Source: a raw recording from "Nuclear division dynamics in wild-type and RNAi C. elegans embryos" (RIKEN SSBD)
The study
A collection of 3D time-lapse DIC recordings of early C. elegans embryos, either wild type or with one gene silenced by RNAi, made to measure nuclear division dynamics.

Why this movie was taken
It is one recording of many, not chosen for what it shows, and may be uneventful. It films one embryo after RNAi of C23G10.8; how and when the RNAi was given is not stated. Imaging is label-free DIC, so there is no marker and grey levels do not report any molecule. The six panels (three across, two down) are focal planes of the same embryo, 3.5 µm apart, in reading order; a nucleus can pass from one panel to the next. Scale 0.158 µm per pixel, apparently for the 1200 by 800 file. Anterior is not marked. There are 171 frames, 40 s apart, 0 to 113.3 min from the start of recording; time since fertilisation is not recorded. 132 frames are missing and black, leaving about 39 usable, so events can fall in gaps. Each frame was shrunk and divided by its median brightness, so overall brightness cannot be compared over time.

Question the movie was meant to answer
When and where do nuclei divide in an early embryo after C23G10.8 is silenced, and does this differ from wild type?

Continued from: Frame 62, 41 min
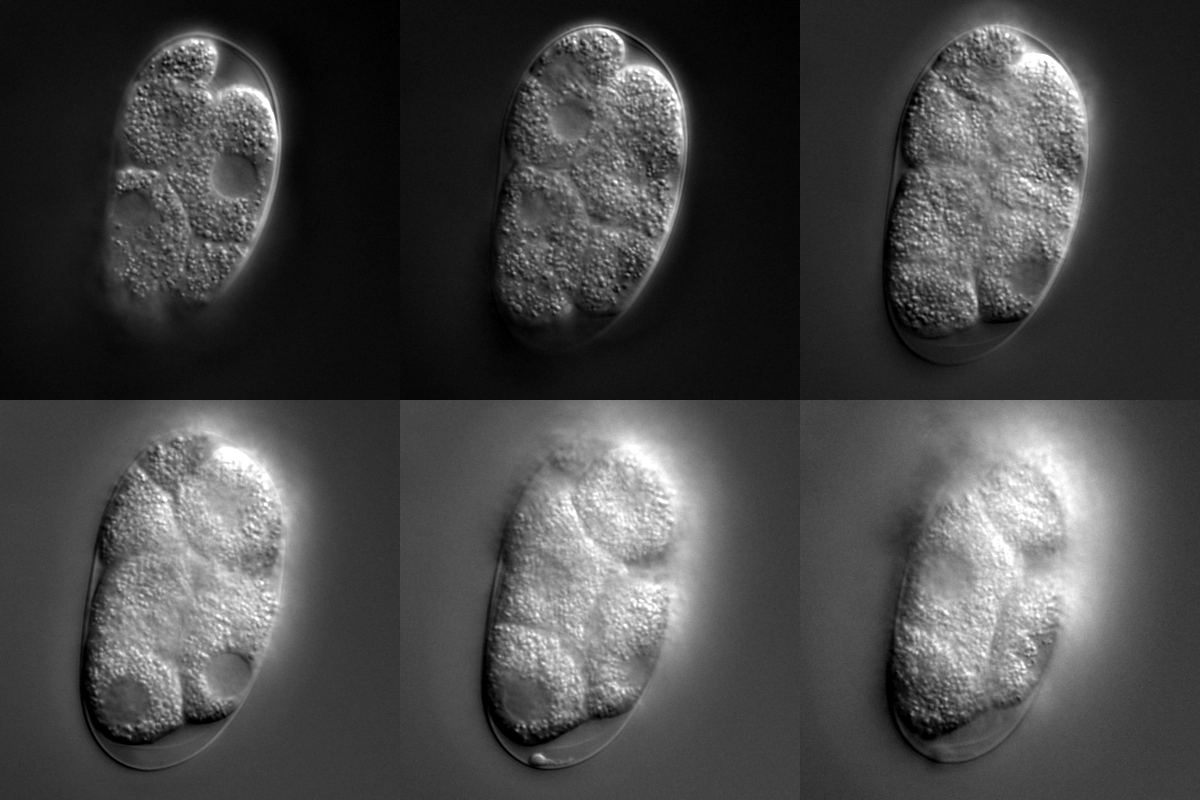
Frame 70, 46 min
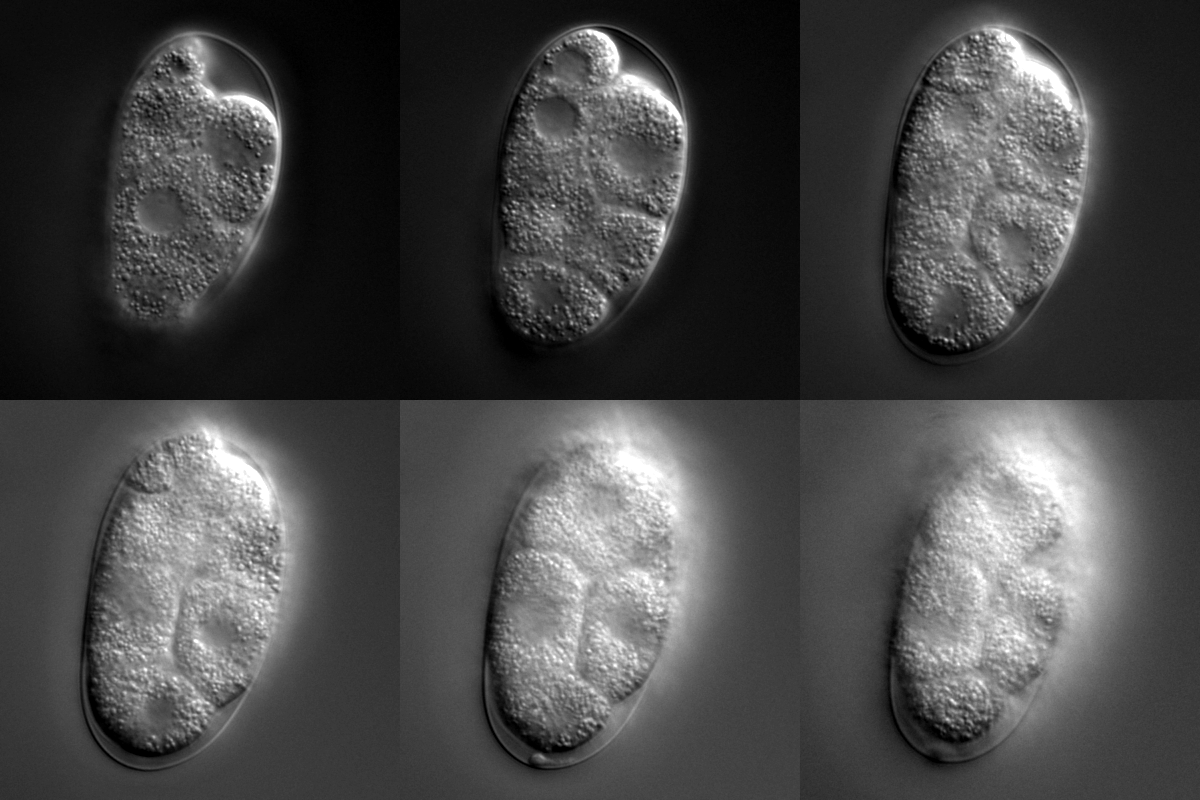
The four AB-derived cells have entered mitosis, almost together, while the embryo is still at eight cells. ABp's shallow daughter had a sharp nucleus at 41 min; it now holds one broad, fuzzy clearing in the first two planes, as expected once the envelope has broken down. Its deep sister, the long deep ventral cell, has a similar soft clearing, and ABa's two daughters, one rounded on the dorsal side and one at the anterior pole, have nuclei with softened outlines. None has a clear cleavage furrow yet, so they are probably between prophase and metaphase.

P3 has a nucleus-like clearing in the second plane beside E, and the streaked link to C is no longer visible, so P2's cytokinesis has probably finished. E keeps its smooth nucleus and MS's has sharpened, so both are still in interphase or prophase. Entry into mitosis about 13 minutes after the last AB round, with E and MS lagging, is near wild-type pace and shows that the four AB sisters still share a clock. The anterior fluid space has shrunk, probably as the rounding AB cells press forward.

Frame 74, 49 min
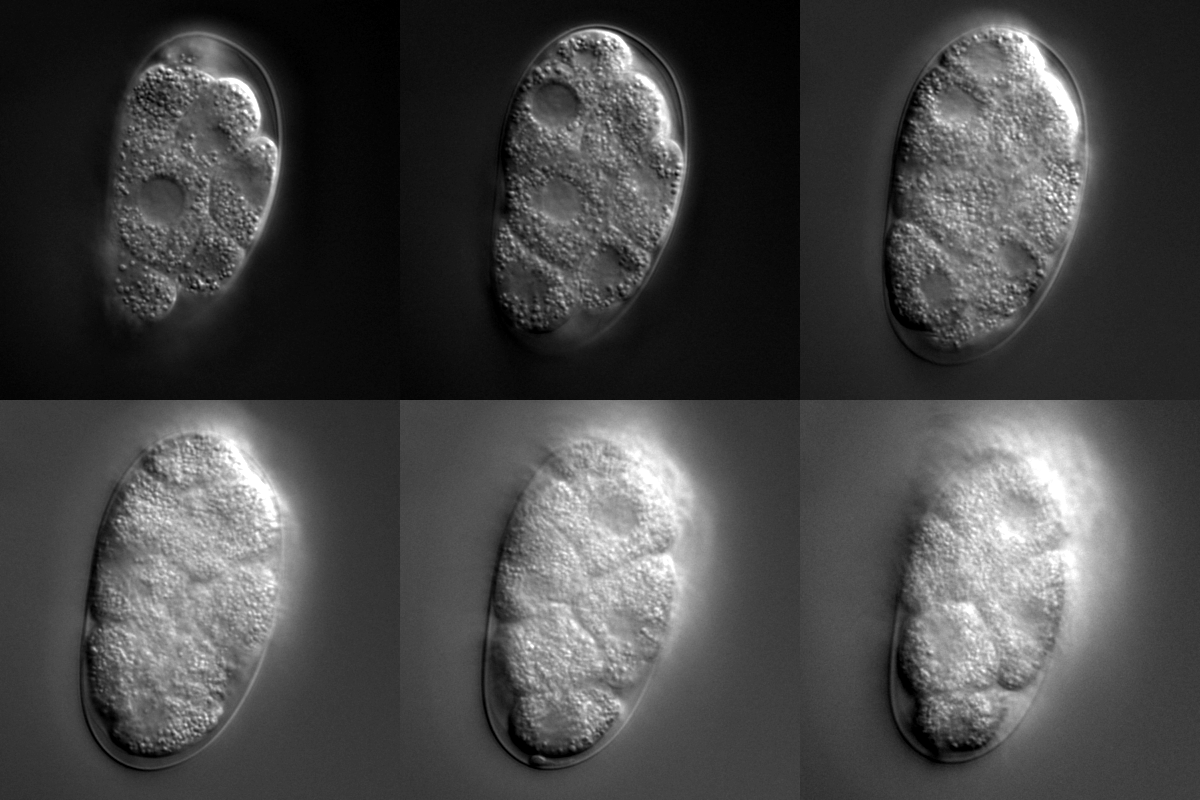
The AB lineage is finishing its four-to-eight division, taking the embryo to about twelve cells while MS and E wait. On the posterior-dorsal side, ABp's shallow daughter has cleaved: its single broad clearing of three minutes ago is gone, and a cleft now separates two lobes in the first plane. Two cells with separate soft nuclei now sit near the anterior pole in the second plane, probably new ABa granddaughters that are re-forming nuclei. The long deep ventral cell now appears split by an indentation, though its sister boundary is less certain.

MS and E keep large, round nuclei, larger and sharper in MS, as expected in late interphase or prophase. A similar nucleus in the deep posterior-dorsal cells is probably C's. In wild type, the AB lineage also cycles faster than these cells.

Roughly 14-16 minutes since the previous AB round, and about 43 minutes since P0's furrow, shows no obvious RNAi delay.

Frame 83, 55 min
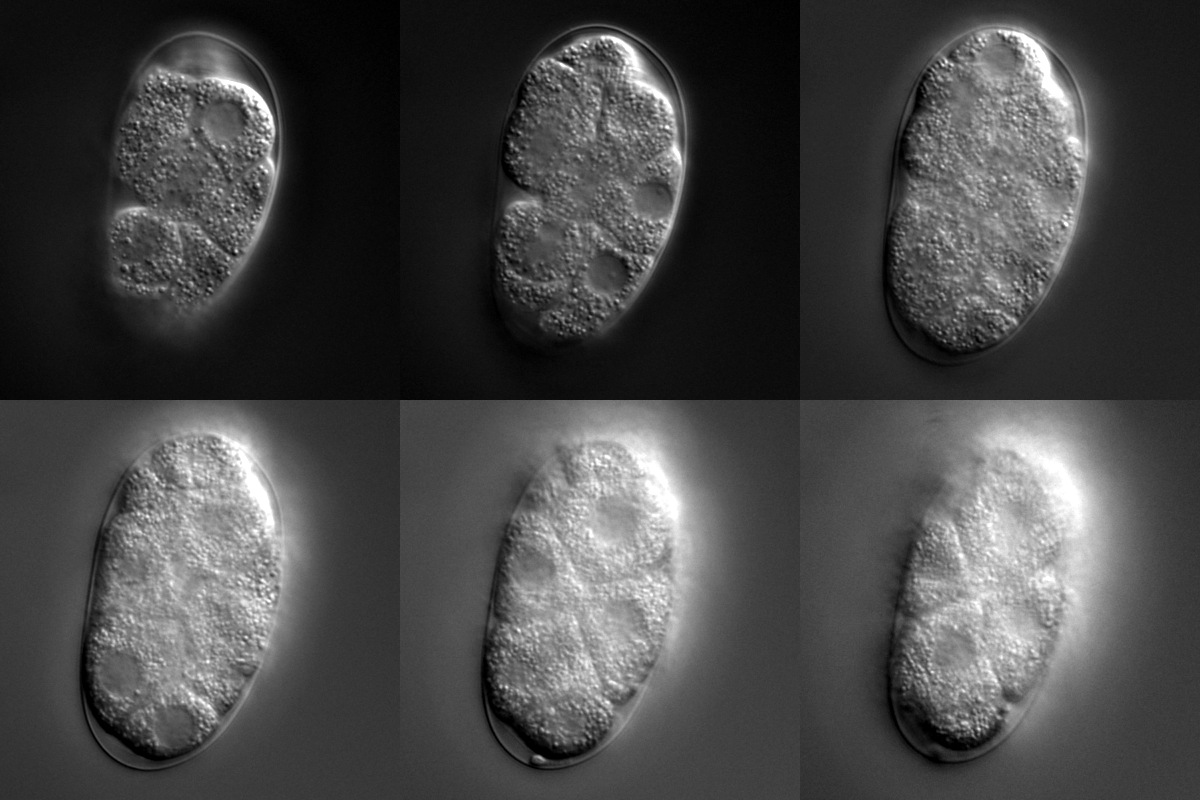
MS and E have left interphase, while the AB-derived cells that divided around 49 min have returned to it. The large round nuclei of MS and E are gone. A cleft from the ventral shell now lies about where MS's nucleus sat, with a rounded, softly cleared cell anterior to it, so MS has probably divided along the long axis. E's territory holds only a broad, diffuse clearing: a spindle or re-forming nuclei, and its furrow cannot be resolved.

Sharp round nuclei now occupy cells along the dorsal flank, near the anterior pole and in the deep planes. One deep anterior-ventral cell, rounded and diffuse at 49 min, has flattened and rebuilt its nucleus, probably through mitotic relaxation and nuclear import.

C's presumed nucleus persists, so it still lags. In wild type, MS and E divide just before C; roughly 18 minutes after EMS's furrow is compatible with that schedule, so no obvious RNAi delay appears at about 13-14 cells.

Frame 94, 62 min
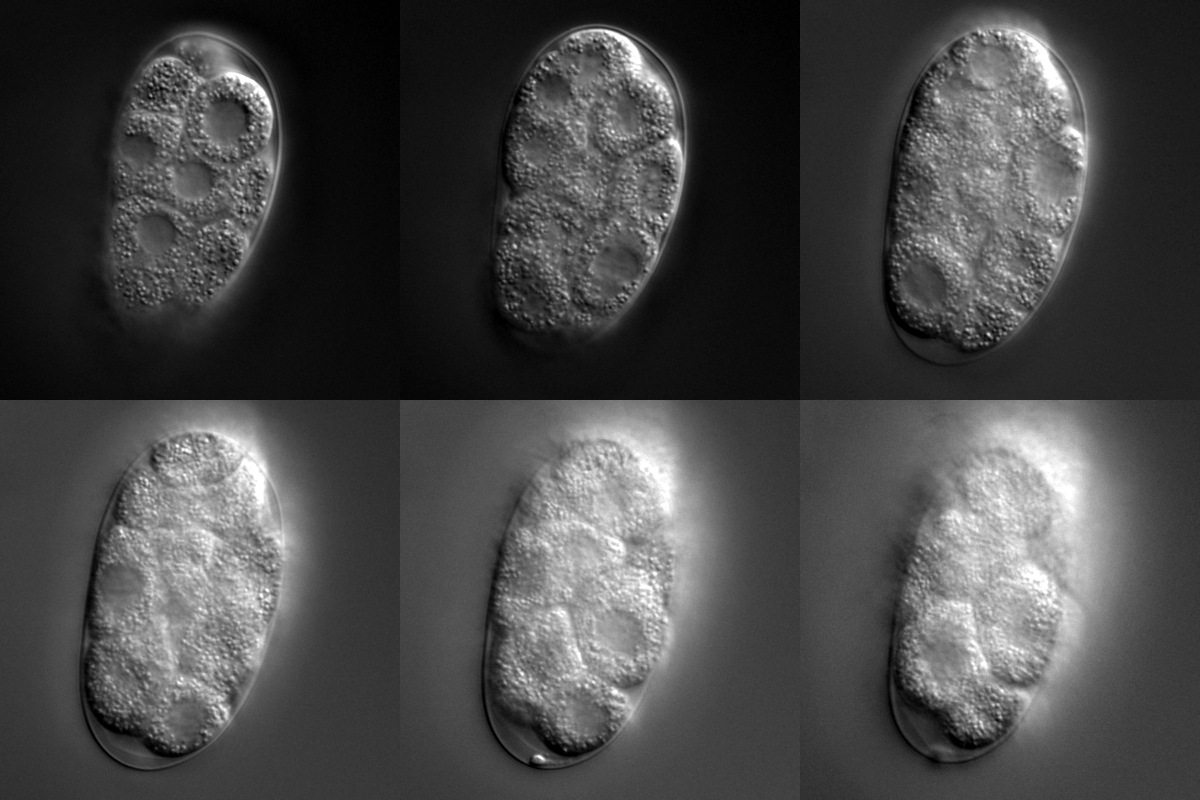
MS and E have both finished dividing, and C has followed them into mitosis. By 57 min two nuclei lie in line along the long axis in E's former territory and two more in MS's, where only diffuse clearings remained at 55 min; they are most simply Ea and Ep, MSa and MSp, still at the surface in the first two planes. The ventral cleft was already shallow by 57 min, probably as daughters flattened and cell contacts spread.

C's presumed deep nucleus had lost its sharp outline by 57 min, when its cell rounded up. By 62 min, curved boundaries and streaked cytoplasm fill that region, suggesting late mitosis or cytokinesis, but its furrow is unresolved. A nucleus at the posterior pole, probably P3's, persists, as expected for the slower germline.

Several AB cells now have larger nuclei ringed by granules and rounder outlines, consistent with late interphase or prophase. About 13 minutes after their last cleavage, they are probably nearing another division round. The order still resembles wild type, with no obvious RNAi defect.

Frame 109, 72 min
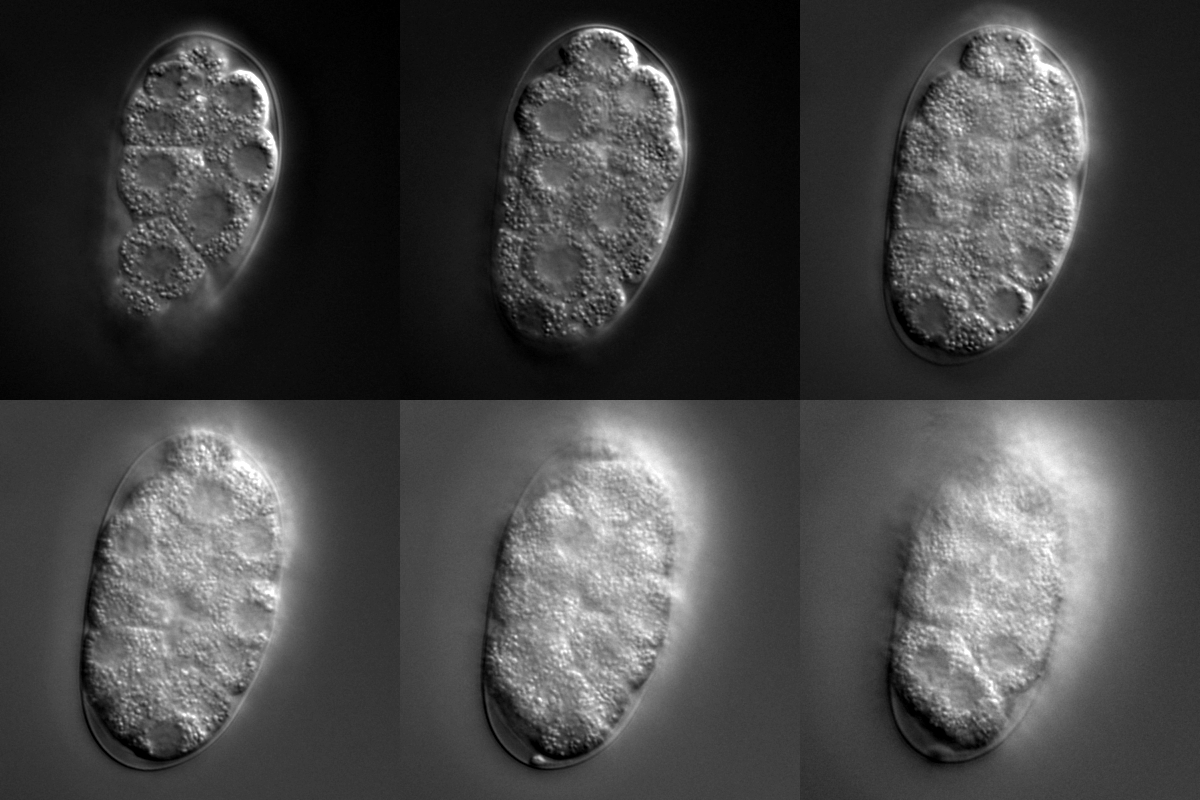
The AB lineage has gone through its eight-to-sixteen division in the unrecorded ten minutes, and P3 has probably just divided too, taking the embryo to roughly 23-24 cells. The rounded posterior-lateral cell that held a large nucleus in the first plane at 62 min has been replaced by smaller cells, each with its own compact nucleus. Near the anterior pole, two smaller nuclei in the third plane lie where one large nucleus dominated before. One deep anterior cell still holds a two-lobed clearing, so the last AB division is only now finishing. Cleavage without growth explains the shrinking cells and nuclei.

P3's single posterior-pole nucleus is gone. A small rounded cell bulges at the pole, and another small cell beside it on the ventral surface, next to Ep, also has a soft clearing: probably D and P4 re-forming nuclei, though no furrow was caught.

The E and MS daughters have not divided. Ea and Ep sit one behind the other at the shallow, ventral surface, and the MS daughters, farther anterior, hold the largest nuclei, ringed by granules as in late interphase or prophase. In other work, gastrulation begins at the 26-cell stage (PMC10081768); no inward movement shows yet. No division defect is evident.

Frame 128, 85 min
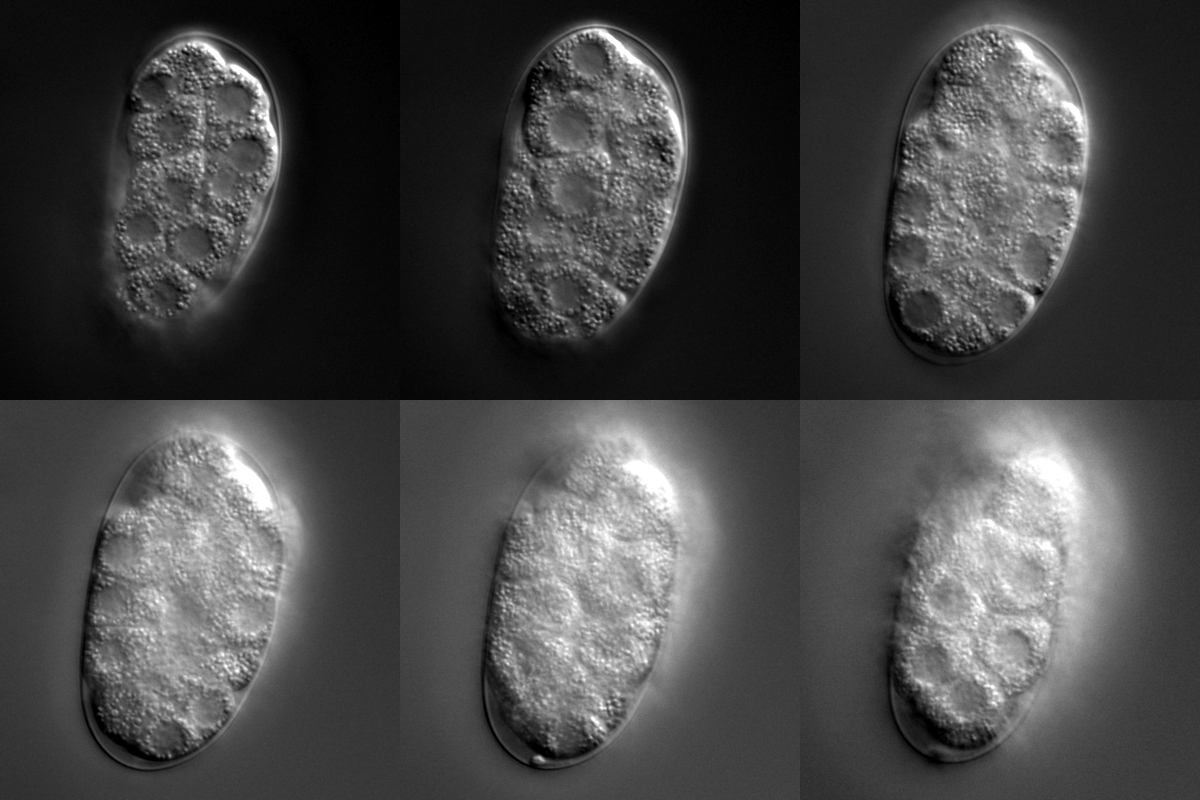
The MS and C daughters have divided while Ea and Ep sit the round out, bringing the embryo to about 28 cells. Between 73 and 78 min the two large-nucleated cells anterior to Ea on the shallow side, probably MSa and MSp, gave way to cells with compact nuclei, about 20 minutes after MS itself cleaved. The deep posterior-dorsal cells with large nuclei at 78 min, probably C's daughters, turned diffuse by 83 and are partitioned differently by 85, so they divided a few minutes later. Anterior in the deepest plane, the AB cell that was finishing mitosis at 72 min is now two cells with separate nuclei. At the posterior pole two sharp nuclei replace soft clearings, confirming that P3's daughters, probably P4 and D, are back in interphase.

The two E nuclei persist in line in the second plane, larger than their neighbours' and increasingly beneath granular cytoplasm. Their long cycle is the wild-type rule: Ea and Ep take about 42 minutes against 23 for the MS daughters, a delay that depends on P2's signal to EMS through wee-1.1 (PMC4152275). Here the MS-first order is therefore normal. Ingression itself is not yet resolved, and no gross division defect is evident.

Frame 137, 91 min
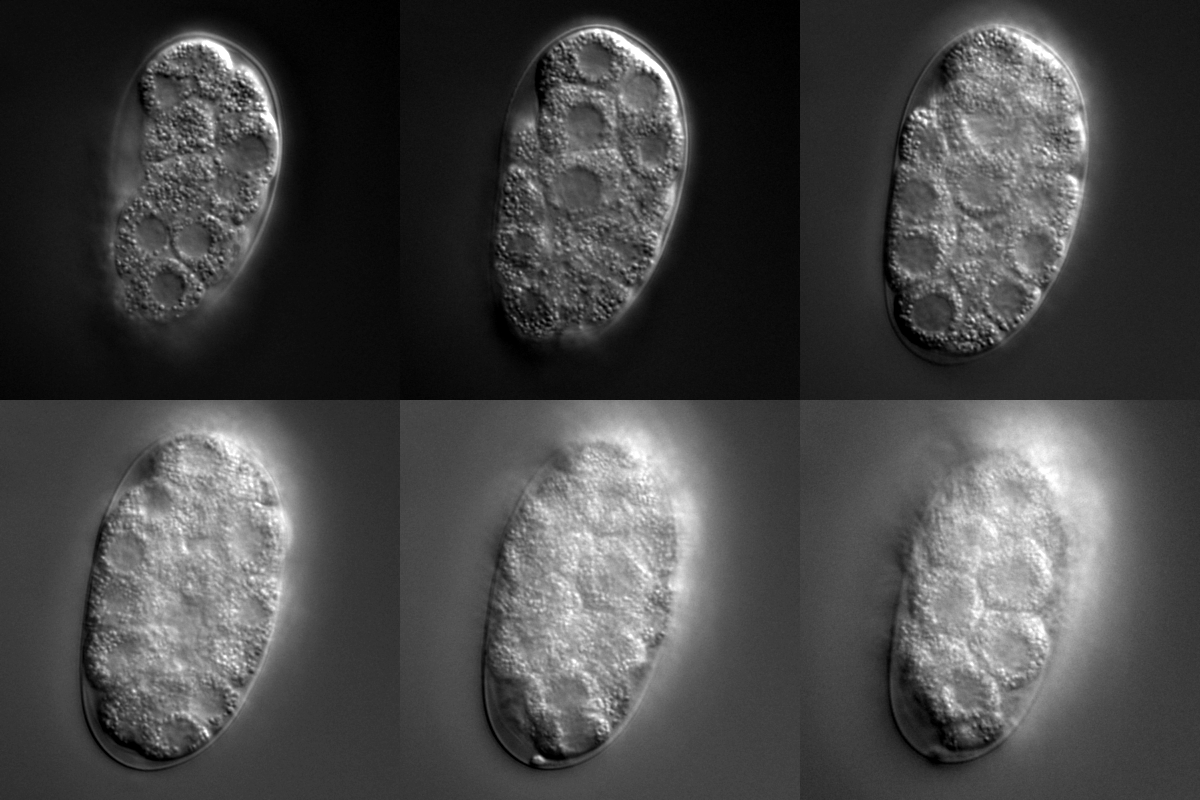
The embryo has mainly rearranged its cells, and the two presumed E daughters, Ea and Ep, now look deeper. Their large nuclei persist in the second plane, but matching rounded clearings have appeared in the third plane, where cytoplasm was diffuse at 85 min. The more posterior nucleus has also shifted a few micrometres from the nearby flank, and a granular cell now lies between it and the shell beside a wider gap. Flank nuclei elsewhere barely moved, so whole-embryo rolling is a poor explanation, though nuclear enlargement or a shift in depth could contribute. In wild type, apical actomyosin contraction pulls these cells inward while neighbours close over them; this supports early gastrulation, but their identity remains inferred.

Posterior cells have spread into the deep fluid pocket at that pole. In the deepest plane, two AB-territory cells have rounded, and their clearings are broader and softer, probably approaching or entering mitosis. No completed division is resolved, and no RNAi defect is evident.

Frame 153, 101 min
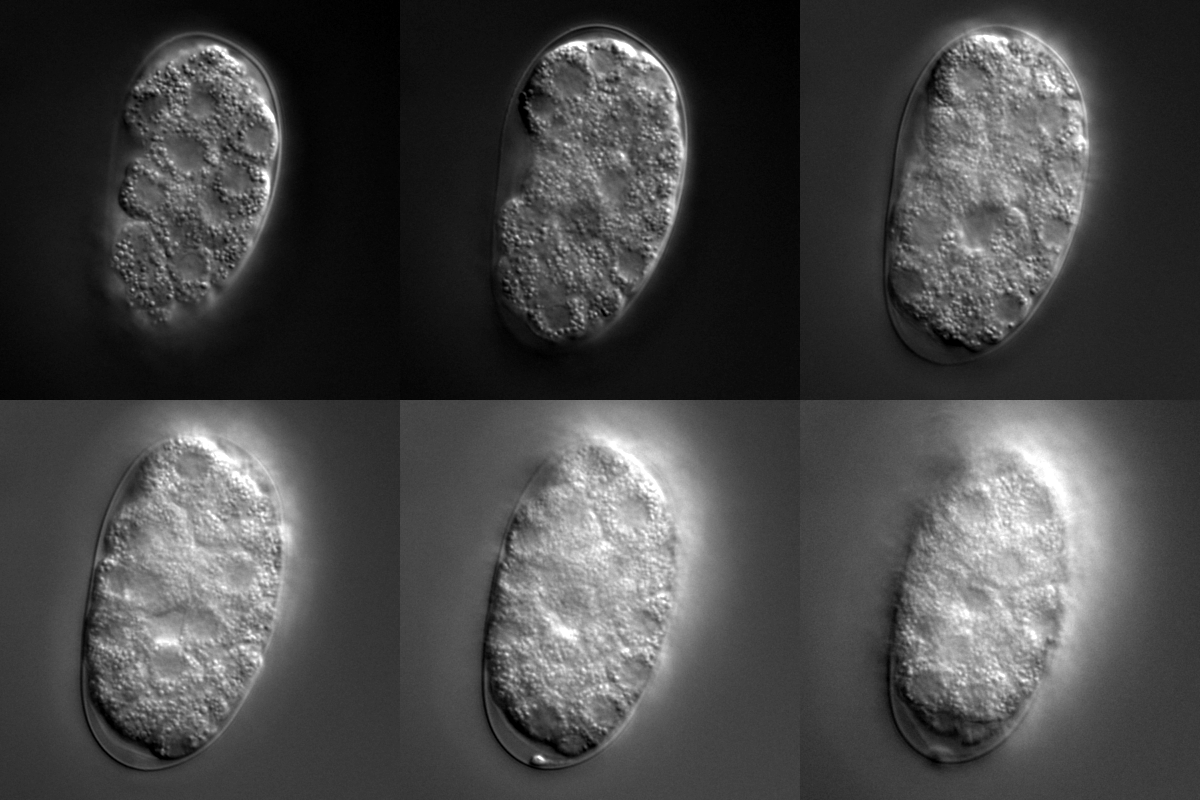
The embryo has gone through another round of cleavage in the unrecorded ten minutes, and Ea and Ep have left the surface layers. The large, rounded AB-territory cells with broad clearings in the deepest plane are gone, replaced by a finer mosaic, so the mitoses suspected at 91 min have probably finished. This is probably AB's sixteen-to-thirty-two division: roughly 30 minutes after the previous AB round fits the 28-minute wild-type cycle at this stage (PMC4152275). An exact count is not possible.

The two large E nuclei have gone from the second plane, where granular cytoplasm now lies, and other cells fill the surface above and much of the flank gap. Ea and Ep have therefore probably been internalised, and their nuclei may be missing because they too are in mitosis; a pale, granule-poor, domed region in the deeper posterior half could be one of them, but no spindle is resolved.

Just anterior to where Ea lay, an angular granule-free space with a bright edge has opened in the third and fourth planes. It matches no earlier nucleus and is probably the blastocoel opening between the interior cells. Cleavage continues without an obvious RNAi arrest.

